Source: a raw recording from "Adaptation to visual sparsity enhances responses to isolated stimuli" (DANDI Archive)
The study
The authors image genetically targeted neurons of the motion-vision pathways in living, head-fixed Drosophila viewing light and dark patterns, and ask whether and how these neurons adapt to stimulus sparsity, that is, whether contrast changes are rare and isolated or dense. The optic lobe is built of repeating columns; neighbouring columns serve neighbouring points of the visual field.

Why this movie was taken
It is one of many recordings across cell types and flies, not chosen for what it shows, so it may be uneventful. Tm1 neurons (OFF-pathway medulla cells; OFF means darkening) express GCaMP6f, brighter when calcium rises (w+; R41G07AD, UAS-GC6f; R74G01DBD). Female, 2-7 days old; one optical plane, 930 nm excitation. Top: background-subtracted fluorescence. Bottom: difference from each pixel's median in this clip (grey none, white brighter, black dimmer). First minute (0 to 59.69 s) of a 13 min recording; 195 frames, each averaging 4 raw frames, about 0.31 s apart at the stated 13 frames/s (the file also carries a conflicting rate of 3). Smoothed, fixed contrast; no motion or bleaching correction added. Stimulus identity and times, scale and orientation are not recorded. Speckle is photon noise; paired black and white edges may be tissue motion; faint stripes may be stray stimulus light.

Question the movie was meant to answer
Does calcium in Tm1 neurons change during visual stimulation, and if so when, where and in which direction?

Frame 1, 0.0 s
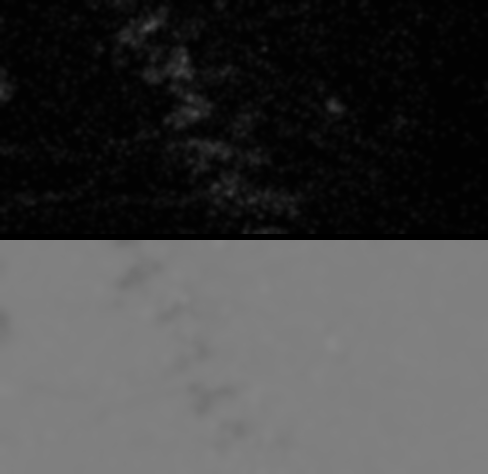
Tm1 neurons carry darkening signals through the fly's OFF motion pathway, one cell per column, so neighbouring cells report neighbouring points in visual space. From other work, each Tm1 receives mainly L2 input in the outer medulla, depolarises when its patch of the visual field darkens, and releases acetylcholine in the first lobula layer, where T5 dendrites compute direction. Calcium entering as the cell depolarises brightens GCaMP6f, so this signal follows output-related activity, smoothed by indicator kinetics and the 0.31 s sampling. The experiment probes whether that response changes when contrast events are rare rather than crowded.

Here a slanting chain of five or so clumps, separated by dim gaps, probably represents neurites of Tm1 cells in successive columns; I cannot tell from this plane whether they are medullary arbors or lobula terminals. The isolated spot beside the chain may be a neurite or soma crossing the plane.

The cells begin at low calcium: the clumps are faint, and several sit slightly below their own median for the minute, along most of the chain and at the tissue edge. That suggests they spend much of the clip more active than now, although a small tissue shift could contribute. One frame cannot show whether a stimulus is present.

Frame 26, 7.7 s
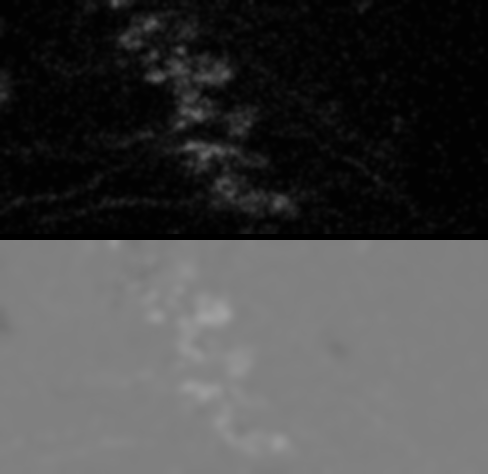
The Tm1 cells respond column by column, with calcium rising in different cells at different times. At 1.2 s the end clump and its neighbour are both strongly raised while the next clump stays near its median. That neighbour then responds largely alone, peaking at 3.4 s. From 4.6 s the responses broaden: at 5.2 s most of the chain brightens, the fourth clump most, together with thin neurites leading to it, and by 6.5 s nearly all of it has fallen back. A second broad round follows at 6.8 to 7.4 s, strongest at first in the far end of the chain. Separate clumps rising without their neighbours, and fading within about a second, fit local depolarisation by each cell's own patch of visual field. Darkening is the likely drive, but stimulus times are unknown.

The thin neurites are probably axons, and calcium rising in them as well as in the arbors argues that whole cells depolarised.

By 7.7 s the second round is subsiding. Its details are less secure: from 7.1 s clumps change outline, arbors appear beside the chain and the isolated spot vanishes, so the tissue shifted through the plane.

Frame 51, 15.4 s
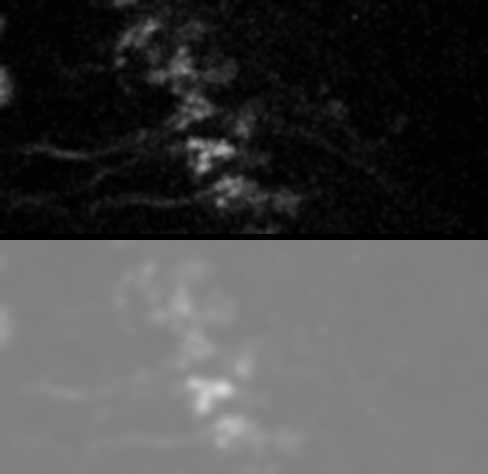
The Tm1 cells respond in a regular rhythm: calcium rises across much of the chain about every 2 s, at 9.2, 11.4, 13.2 to 13.5 and 15.4 s, and falls to near baseline between rounds. With the earlier peaks at 5.2 and 6.8 s this makes six rounds, too regular for independent spontaneous activity, so a repeating stimulus is likely. In another fly of this study, ON-pathway Mi1 cells show nearly the same rhythm over these seconds.

Within a round the cells are not synchronous. At 8.9 s both chain ends and the second clump are raised, and at 12.9 s the two ends are, while the fourth stays low; about 0.3 to 0.6 s later the fourth fills most strongly. Different patches of the visual field are thus probably darkened in turn. By 15.4 s the fourth clump leads, then the fifth, and several thin neurites brighten too.

The tissue remains shifted until about 14.2 s, when the isolated spot returns, so the middle dips at 12.9 s may not be lower calcium. Movement cannot set the rhythm, since the rounds continue before, during and after it.

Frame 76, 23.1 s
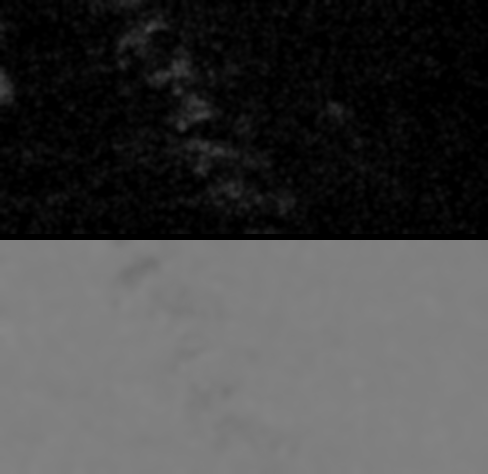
The Tm1 cells finish their rhythmic responses and then fall silent. In the round under way at 15.4 s the second clump fills intensely by 15.7 s while the fourth fades, and most cells are near their medians by 16.6 s. A last broad round peaks at 17.2 to 17.5 s, with the fourth and second clumps highest; at 17.8 s the second and fifth are slower to clear, and by 18.5 s calcium is back to baseline. Two seconds later no further round comes, and the columns stay at or just below their medians until about 21.2 s. The drive that had recurred every 2 s has probably stopped.

At 21.8 s only the third clump, the terminal lobe beside the fifth and an edge patch beyond the first clump rise. That lobe brightens without the fifth clump, so it is probably a sixth column, which my earlier count merged. A neurite running toward the third clump brightens briefly with it, but fades while the clump is still rising, so its owner is uncertain.

By 23.1 s the cells again rest at or slightly below median, which probably marks low calcium without drive; active inhibition by brightening is possible but unproven.

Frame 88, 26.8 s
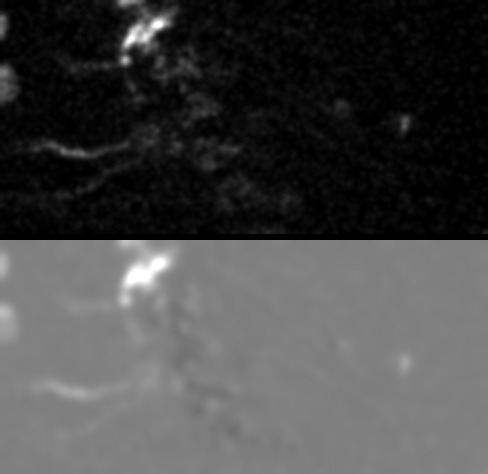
The Tm1 cells stay quiet for several seconds, then one end of the chain takes up a large amount of calcium. From 23.1 to 24.9 s all columns sit near or below their medians. At 25.5 s the first clump and the edge patch beyond it rise weakly, and they fall back by 26.2 s. At 26.8 s both brighten strongly, the first clump to about twice its highest level so far, as does the thin neurite meeting it, probably its axon. The first clump keeps its outline, so real calcium entry fits best. Its column is strongly driven while its neighbours are not, and the jump within 0.3 s suits abrupt local darkening, though no stimulus time confirms this.

A distant spot lights up at the same moment, as it did when the first clump responded at 1.2 to 1.5 s, so it is probably an active neurite of that cell or a close neighbour. An upper neurite also fills strongly, and a lower one weakly, without the clumps they run toward; they may belong to active cells whose arbors lie outside the plane. The middle clumps do shift sideways here, so their dips are weak evidence of inhibition.

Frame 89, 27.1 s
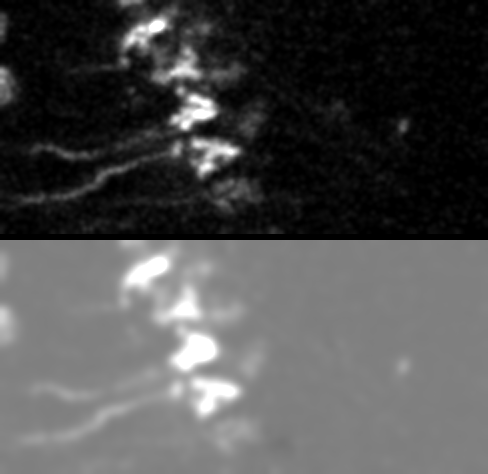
The Tm1 response spreads from one end column to most of the chain: within one 0.31 s sample the second, third and fourth clumps fill with calcium, the third and fourth most, while the first climbs a little further. The fifth rises modestly and the sixth does not, so the front has not yet reached that end. A dark feature reaching neighbouring patches of the visual field in turn could do this. In the middle clumps calcium climbs to well over twice anything reached during the rhythmic rounds of the first 18 s, except in the second and fourth, where the margin is smaller.

Movement cannot explain the rise: the chain sits sideways by a similar amount in both samples, yet the third and fourth go from just below their medians to far above. Arbors beside the chain brighten along with the clumps next to them and are probably active too.

The lower neurite fills up to a node beside the fourth clump and is probably that cell's axon. The upper one was already active at 26.8 s, when the third clump toward which it runs was silent, and it is slightly dimmer now. It therefore more likely belongs to another cell whose arbor lies outside this plane.

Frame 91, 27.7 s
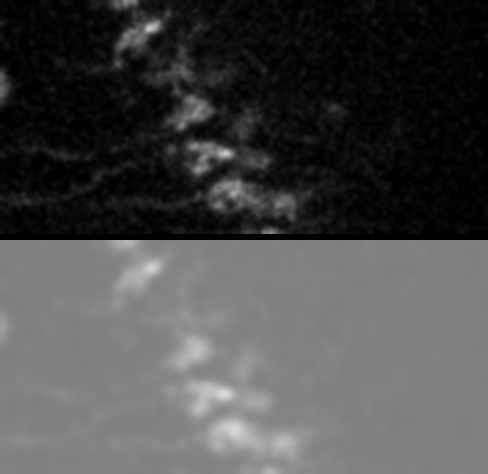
The Tm1 response completes a pass along the chain and begins to decline. At 27.4 s the fifth clump fills with calcium, together with a neurite running to it, probably its axon. An edge patch beyond the sixth column fills as well and the sixth itself rises clearly, while the first and second clumps are already fading. The order from first to last column, over about 0.6 s, strengthens the idea of a dark feature crossing neighbouring patches of the visual field and weakens simultaneous darkening, although columns could also differ in latency.

The tissue shifts back toward its usual position in these samples, which may sharpen or blur some outlines. The distant spot also dims, but it does so with the first clump, so its calcium is probably falling. The fifth clump brightens largely within its earlier outline, with its axon, so calcium entry fits best there.

By 27.7 s the second clump is near its median, and the third to fifth have lost about half or more of their excess, with their axons. The first, third, fourth and fifth all remain well above baseline, and the sixth holds its rise. This fall probably reflects calcium clearance after drive ends, filtered by GCaMP6f's own decay.

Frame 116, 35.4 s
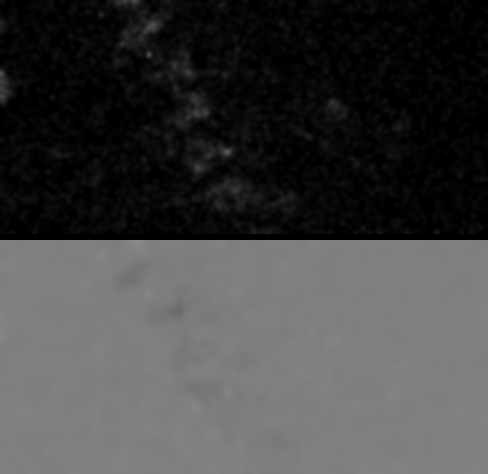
The Tm1 columns clear their calcium and then stay mostly quiet for about seven seconds. By 28.3 s the third to fifth columns have lost most of the excess left from the pass, and by 28.9 s the chain and its axons have dimmed nearly to baseline, with a weak excess left mainly in the sixth, which had risen slightly again at 28.6 s. Loss of the axonal signal along with the arbors fits whole cells ending their response.

From 29.5 s the cells hover at or slightly below their medians, with no broad rise, so drive to these columns is probably weak or absent. The clearest exception is the edge patch beyond the first column, which brightens strongly for one sample at 32.6 s while the chain stays near baseline; this may be a local response in a neighbouring cell, although a cell cut by the edge of the field is also the most sensitive to small movements. The small, patchy dips elsewhere do not show inhibition. At 34.2 to 34.5 s the first column alone is very slightly raised, and it is below its median by 35.4 s. The silence alone says nothing about adaptation.

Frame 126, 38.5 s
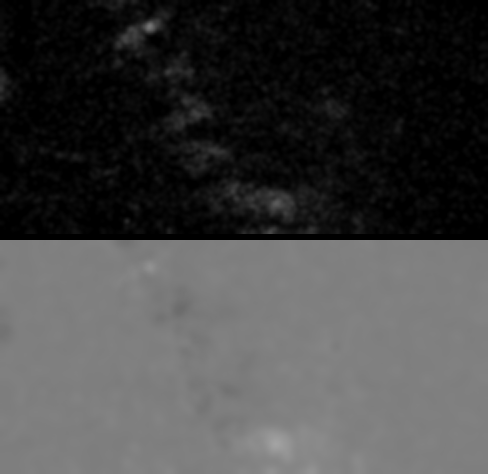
The Tm1 columns stay quiet for about two and a half more seconds, then the sixth takes up calcium largely alone. From 35.4 to 37.8 s the arbors hover at or slightly below their medians, so drive to them remains weak. At 36.6 to 36.9 s the upper neurite, running toward the third and fourth clumps, brightens faintly, but neither arbor rises and it has faded by 37.5 s. As at 26.8 s it is active without them, which again suggests a cell whose arbor lies elsewhere.

By 38.5 s the sixth column is well above its median, with weaker rises in the edge patch beyond it and at one spot in the first column. The second to fourth columns stay slightly low. A labelled structure at the tissue edge dims and the chain moves slightly, so the tissue probably shifted, but the size of the sixth column's rise favours calcium entry, probably from darkening confined to its patch. This response begins at the opposite end from the 26.8 s one, though spread is not yet visible.

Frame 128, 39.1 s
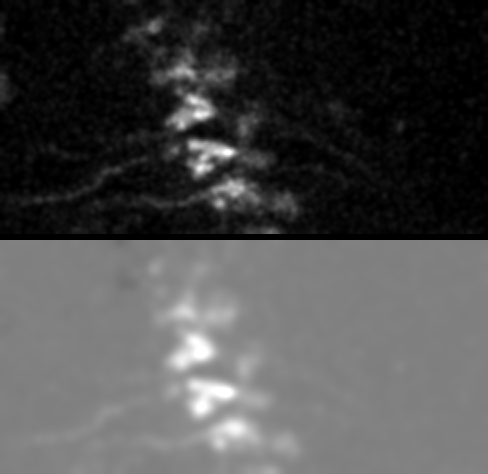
The Tm1 response now sweeps along the chain in the opposite order to the 26.8 s pass. After the sixth column's start, the fifth, the sixth and the edge patch beyond fill with calcium by 38.8 s, with the fifth's axon and a weaker rise in the fourth. By 39.1 s the third and fourth lead, the second rises and the first barely responds, while the fifth and sixth are already fading. Fixed latency differences between columns cannot easily give both orders, so a dark feature crossing the visual field in opposite directions becomes more likely. In other work single Tm1 cells are not direction-selective; such order across columns is what T5 could read.

Tissue movement blurs the fourth's timing: it looks stretched at 38.8 s and compact at 39.1 s, with side arbors appearing. Its axon and the fifth's are now active, supporting whole-cell depolarisation. Faint neurites also appear on the chain's other side, perhaps continuations of these cells.

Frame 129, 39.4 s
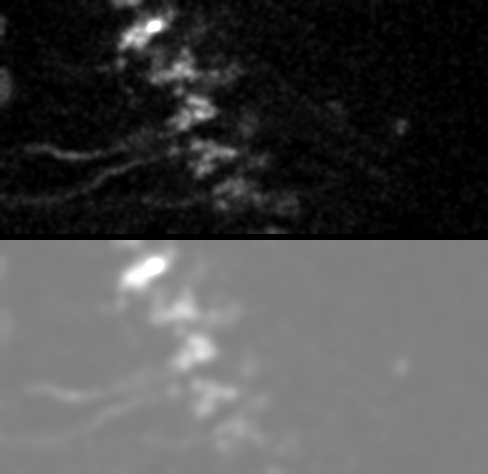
The Tm1 response reaches the far end of the chain: the first column, barely active at 39.1 s, now fills strongly with calcium, and the edge patch beyond it rises too. The second column climbs slightly further, the third fades moderately, and the fourth to sixth drop sharply. Both the rise and the decay thus run from sixth to first in about 0.9 s, completing the reverse of the 26.8 s pass. This fits a dark feature leaving each cell's patch of the visual field in turn, with clearance smoothed by GCaMP6f decay.

The fifth's axon fades with its arbor, as a whole-cell response should. The upper neurite brightens while the third arbor, toward which it runs, dims; at 26.8 s it was active before that arbor. Late in this pass and early in that one, it probably belongs to a cell outside the plane whose patch of the visual field lies nearer the first column's end. The distant spot brightens with the first column, as it did at 1.2 and 26.8 s, so it too is probably calcium in that cell or a close neighbour. The tissue has moved little since 39.1 s, so movement cannot produce this ordered pattern.

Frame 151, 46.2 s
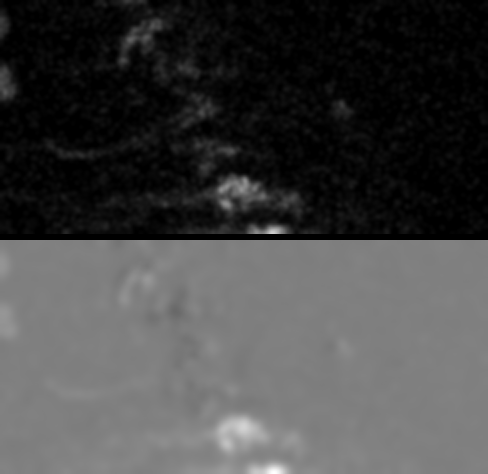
The Tm1 cells clear the calcium from the sweep, pass through a weaker second wave, then rest before responding again at the sixth-column end. At 39.7 s the first column, last to peak, is still strongly raised while the second to fifth are low, so decay follows the order of the rise. Calcium then rises again in sequence: the sixth at 40.0 s, the fourth at 40.3 s, the third and second at 40.6 s and the first at 41.2 s, each well below its sweep peak. This echo runs in the sweep's own direction, so a second, weaker dark feature is possible, though a delayed circuit response is not excluded.

From 42.2 s most columns stay near baseline, but the first rises modestly at 43.4 s, the third responds almost alone at 44.3 s, with a short neurite meeting it, and the fourth weakly at 45.5 s. These isolated rises may be small local darkenings or spontaneous activity.

At 46.2 s the fifth column and the edge patch beyond the sixth are well above their medians, while the sixth rises less. A faint neurite leading to the fifth brightens too, supporting whole-cell depolarisation. The tissue has shifted slightly, but this strong, local rise favours calcium entry.

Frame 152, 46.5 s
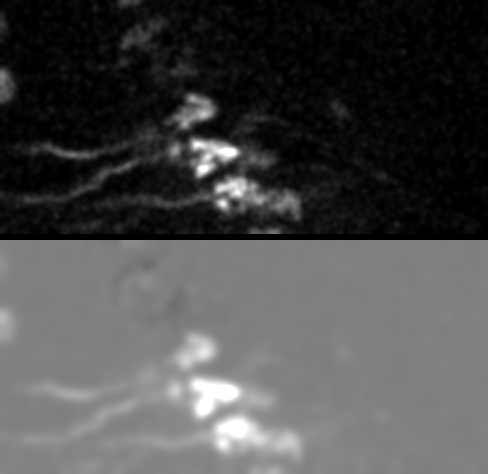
The Tm1 response spreads toward the first column, as it did at 38.5 s: within one 0.31 s sample the fourth column goes from near its median to the strongest signal, and the third rises more moderately. The fifth climbs further within a similar outline, while the edge patch beyond the sixth, active earlier, has already lost most of its excess. The first and second columns remain near baseline. Early columns falling as later ones rise again suggests a dark feature crossing neighbouring patches of the visual field.

The match is imperfect: the sixth led the fifth at 38.5 s but now rises after it, so the feature may differ in path or shape.

The fourth's and fifth's axons fill with calcium alongside their arbors, supporting whole-cell depolarisation. The upper neurite fills strongly too, although the third arbor is only partly active and the first column is silent. In the 38.5 s pass it came late, with the first column; now it comes early. Its cell's patch probably lies off the line of this chain, so the two features may have travelled in somewhat different directions. The tissue position has barely changed since 46.2 s, so movement is unlikely to explain such large rises.

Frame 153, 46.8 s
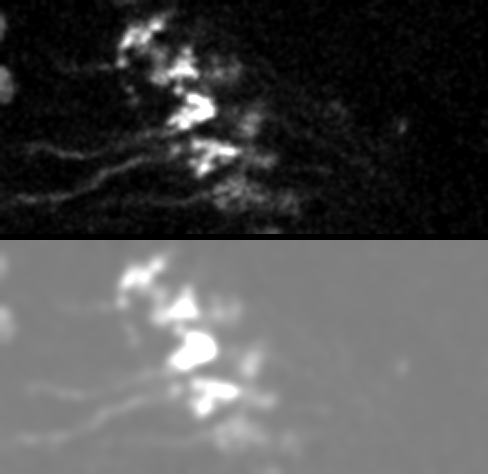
The Tm1 response now reaches the far end of the chain. Within one 0.31 s sample the first and second columns go from near their medians to strong calcium signals, and the third climbs to become the brightest. The fourth fades slightly, while the fifth and sixth drop sharply. Activity thus passes from the fifth to the first column in about 0.6 s, in the same direction as at 38.5 s, which supports repeated passage of a dark feature across the visual field. The first and second rise in the same sample, so their order is unresolved.

The fifth's axon fades with its arbor, and a faint neurite toward the first brightens with that one, fitting whole-cell responses. A neurite visibly meets the third arbor and stays bright while the far part of the upper neurite halves, so two processes probably overlap there: one belonging to the third cell and another to a cell outside the plane. Side arbors brighten beside the second to fourth columns in step with them; they are probably active branches or neighbouring cells, since the tissue position hardly changes. The third and fourth keep their outlines, so movement cannot easily explain their opposite changes.

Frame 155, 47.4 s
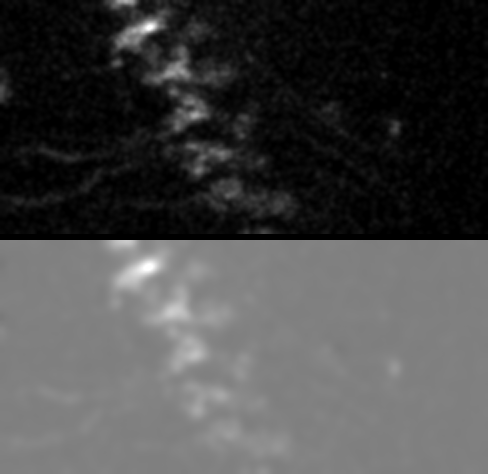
The Tm1 response runs off the end of the chain and then clears. At 47.1 s the first column climbs further and the edge patch beyond it fills strongly with calcium, while the second roughly holds its level and the third and fourth drop sharply. The first therefore peaks after its neighbours, which settles the order left open at 46.8 s and extends the sweep one patch past the chain, as a dark feature moving on across the visual field would do.

By 47.4 s every main column from first to fourth has dimmed, with the first still highest. The third loses much of its excess within one 0.31 s sample, a rapid clearance that suggests drive ended abruptly. The fourth's axon fades too, supporting a whole-cell decline.

The labelled edge structures recede and the chain shifts slightly, so the tissue is moving, but the arbors largely keep their outlines as they dim. The sixth column's faint excess at 47.4 s is too small to call a new response.

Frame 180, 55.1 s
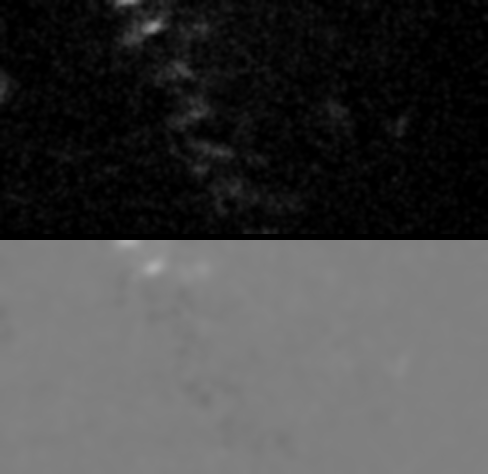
The Tm1 columns clear the calcium from the sweep unevenly and then rest for about six seconds, until the first-column end becomes active again. The third column rises slightly once more at 47.7 s, and the first, which had fallen well back by then, takes up calcium again at 48.0 s, with the distant spot. This weaker second response again runs toward the first column, like the echo after the 38.5 s pass. By 48.6 s most columns are near their medians and only the first keeps a small excess, gone by 49.8 s. At that time the fifth rises slightly and its axon becomes visible, possibly a weak whole-cell response. From 51.1 to 54.8 s the chain hovers around its median with small, patchy changes, so drive is probably weak.

At 55.1 s the edge patch beyond the first column rises clearly and part of the first column modestly, while the other columns stay at or slightly below theirs. This resembles the start of the 26.8 s pass, but spread is not yet visible. The distant spot brightens too, as it has whenever the first column was strongly driven, so the rise is probably calcium. The slight dips elsewhere do not establish inhibition.

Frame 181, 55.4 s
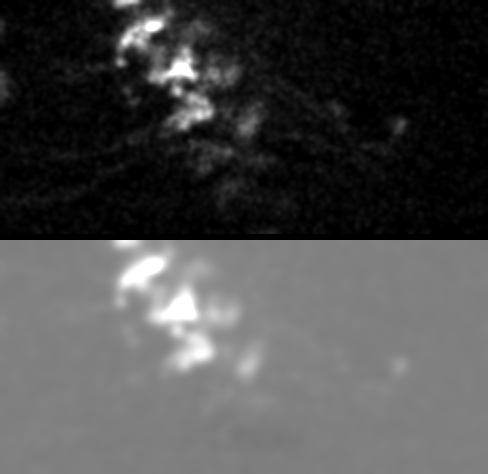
The Tm1 response spreads from the first-column end along the chain: within one 0.31 s sample the second and third columns go from near their medians to strong calcium signals, and the first, already rising, fills across its whole curved arbor. The fourth rises only slightly, and the fifth and sixth stay near baseline. This graded front runs in the same direction as the 26.8 s pass and supports a dark feature again moving across neighbouring patches of the visual field, though it has not visibly reached the far end. The first column's rise at 55.1 s therefore probably was the start of real drive.

Arbors beside the second and third columns also brighten, and the distant spot lights up strongly with the first column. The chain has hardly moved, so these are probably active branches or neighbouring cells. The neurite meeting the first column brightens with it, while those of the still inactive fourth and fifth stay dark, as whole-cell responses would predict. The upper neurite is almost silent although the third arbor is strongly active, further evidence that most of it belongs to another cell.

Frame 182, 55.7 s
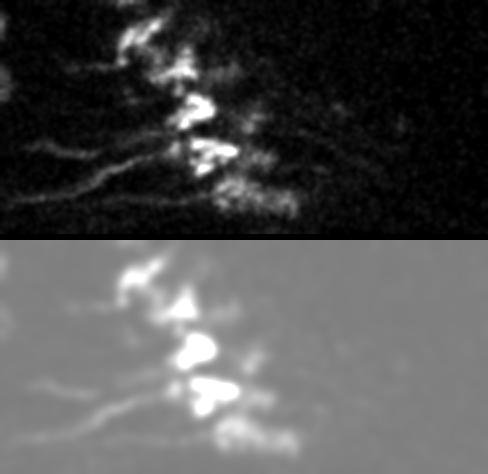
The Tm1 response moves on toward the sixth-column end: within one 0.31 s sample the fourth column goes from barely raised to very strong calcium, the third climbs further, and the fifth and sixth fill as well, though the fifth is still below its strongest earlier levels. The first and second columns and the edge patch beyond the first are already fading. Early columns falling as later ones rise repeats the first-to-sixth order of the 26.8 s pass, so a dark feature crossing the visual field in either direction on different passes remains the best explanation.

The fourth's axon brightens strongly up to its node, and the fifth's brightens with its arbor. Both were dark at 55.4 s, when their arbors were, so arbor and axon switch on together as whole-cell depolarisation predicts. The upper neurite also fills now, one sample after the third arbor became strongly active, whereas in the 26.8 s pass it led that arbor; its cell probably sees a patch off the line of this chain. The distant spot fades along with the first column. The chain moves only slightly and the third keeps its outline as it brightens, so movement alone is an unlikely cause.

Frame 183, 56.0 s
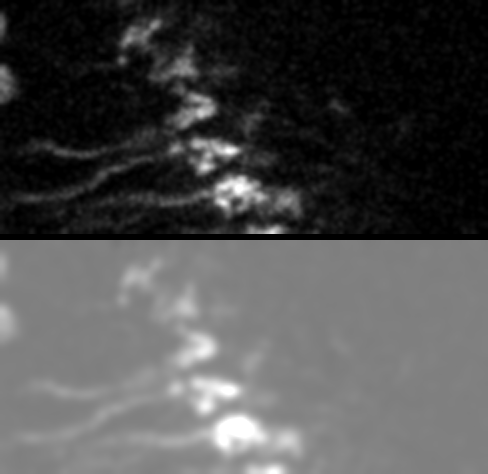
The Tm1 response reaches the sixth-column end. Within one 0.31 s sample, the fifth column goes from moderate to the strongest calcium signal, and the edge patch beyond the sixth goes from near baseline to strongly active. The first to third columns drop sharply and the fourth falls moderately, so activity has crossed the chain in about 0.9 s, completing a second pass in the 26.8 s direction. The sixth, already raised, climbs a little further to as high a level as it has reached in any pass. It looks modest only beside its neighbours: this arbor is dimmer at rest and in every response, so it probably holds less indicator or lies partly outside the plane.

The fifth's axon brightens with its arbor, supporting whole-cell depolarisation. A fainter neurite also appears alongside it and may belong to the edge-patch cell. The upper neurite stays bright while the third arbor fades, as expected if it belongs to another cell. A labelled edge structure brightens as well and may be active. The tissue position changes little, and the third to fifth keep similar outlines, so their opposite changes are probably calcium.

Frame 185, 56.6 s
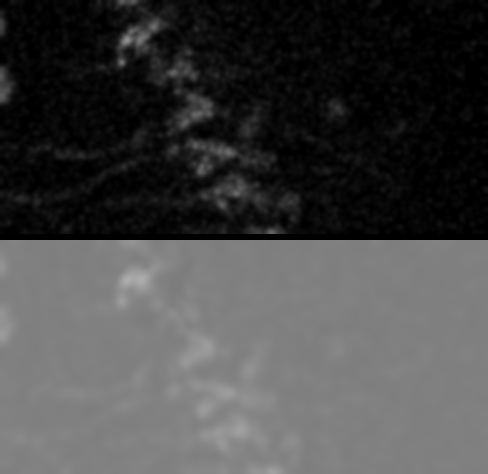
The Tm1 response runs off the sixth-column end and clears. By 56.3 s the third to sixth columns have all lost much of their calcium signal, including the fifth, which had only just peaked. The edge patch beyond the sixth stays strongly raised, then falls by 56.6 s. This late patch extends the pass one position beyond the chain, mirroring the 47.1 s exit at the other end, as a dark feature leaving these cells' visual field would. The axons fade with their arbors, fitting the end of whole-cell responses, with drive stopping and calcium being cleared.

The first column breaks the pattern: it had already faded, yet rises slightly at 56.3 s and is the most raised main column at 56.6 s. It may be receiving weak new drive, but its change is small. The tissue is also shifting, since the fifth's outline loosens and the edge structures dim; movement may exaggerate the fifth's loss, but a uniform loss of focus would not spare the first column and the edge patch at 56.3 s.

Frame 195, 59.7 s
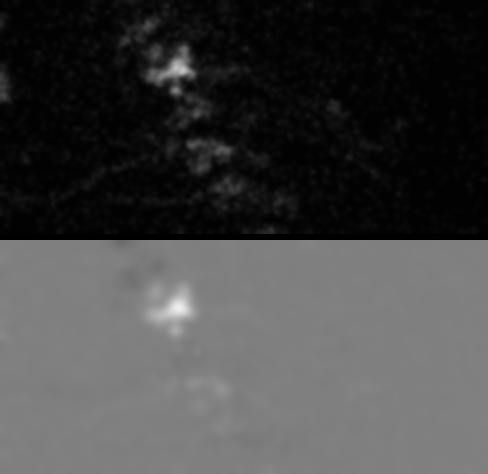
The Tm1 cells shift from an ordered sweep to a weaker second response, then to columns firing calcium signals almost alone. By 56.9 s the first to fourth columns have nearly cleared. At 57.2 s the chain rises again, the fifth column most, with its axon and the edge patch beyond the sixth; at 57.5 s the third peaks and the first rises strongly while the fifth fades, and at 57.8 s the first is highest. This second response thus runs roughly from the sixth end toward the first, opposite to the sweep just before it, perhaps a returning or differently placed feature.

Most columns near baseline by 58.2 s. The third starts to rise at 58.5 s and at 58.8 s fills strongly, with only a modest rise in the fifth; it has lost most of its signal by 59.1 s. The second rises at 59.4 s and is strong at 59.7 s, while the third is back near its median. The arbors keep their outlines, so tissue shift is an unlikely cause.

Such isolation fits small, separate darkenings, though a slower feature moving from third to second is possible. These strong late responses show no obvious loss of responsiveness over the minute. The first column's slight dip does not prove inhibition.

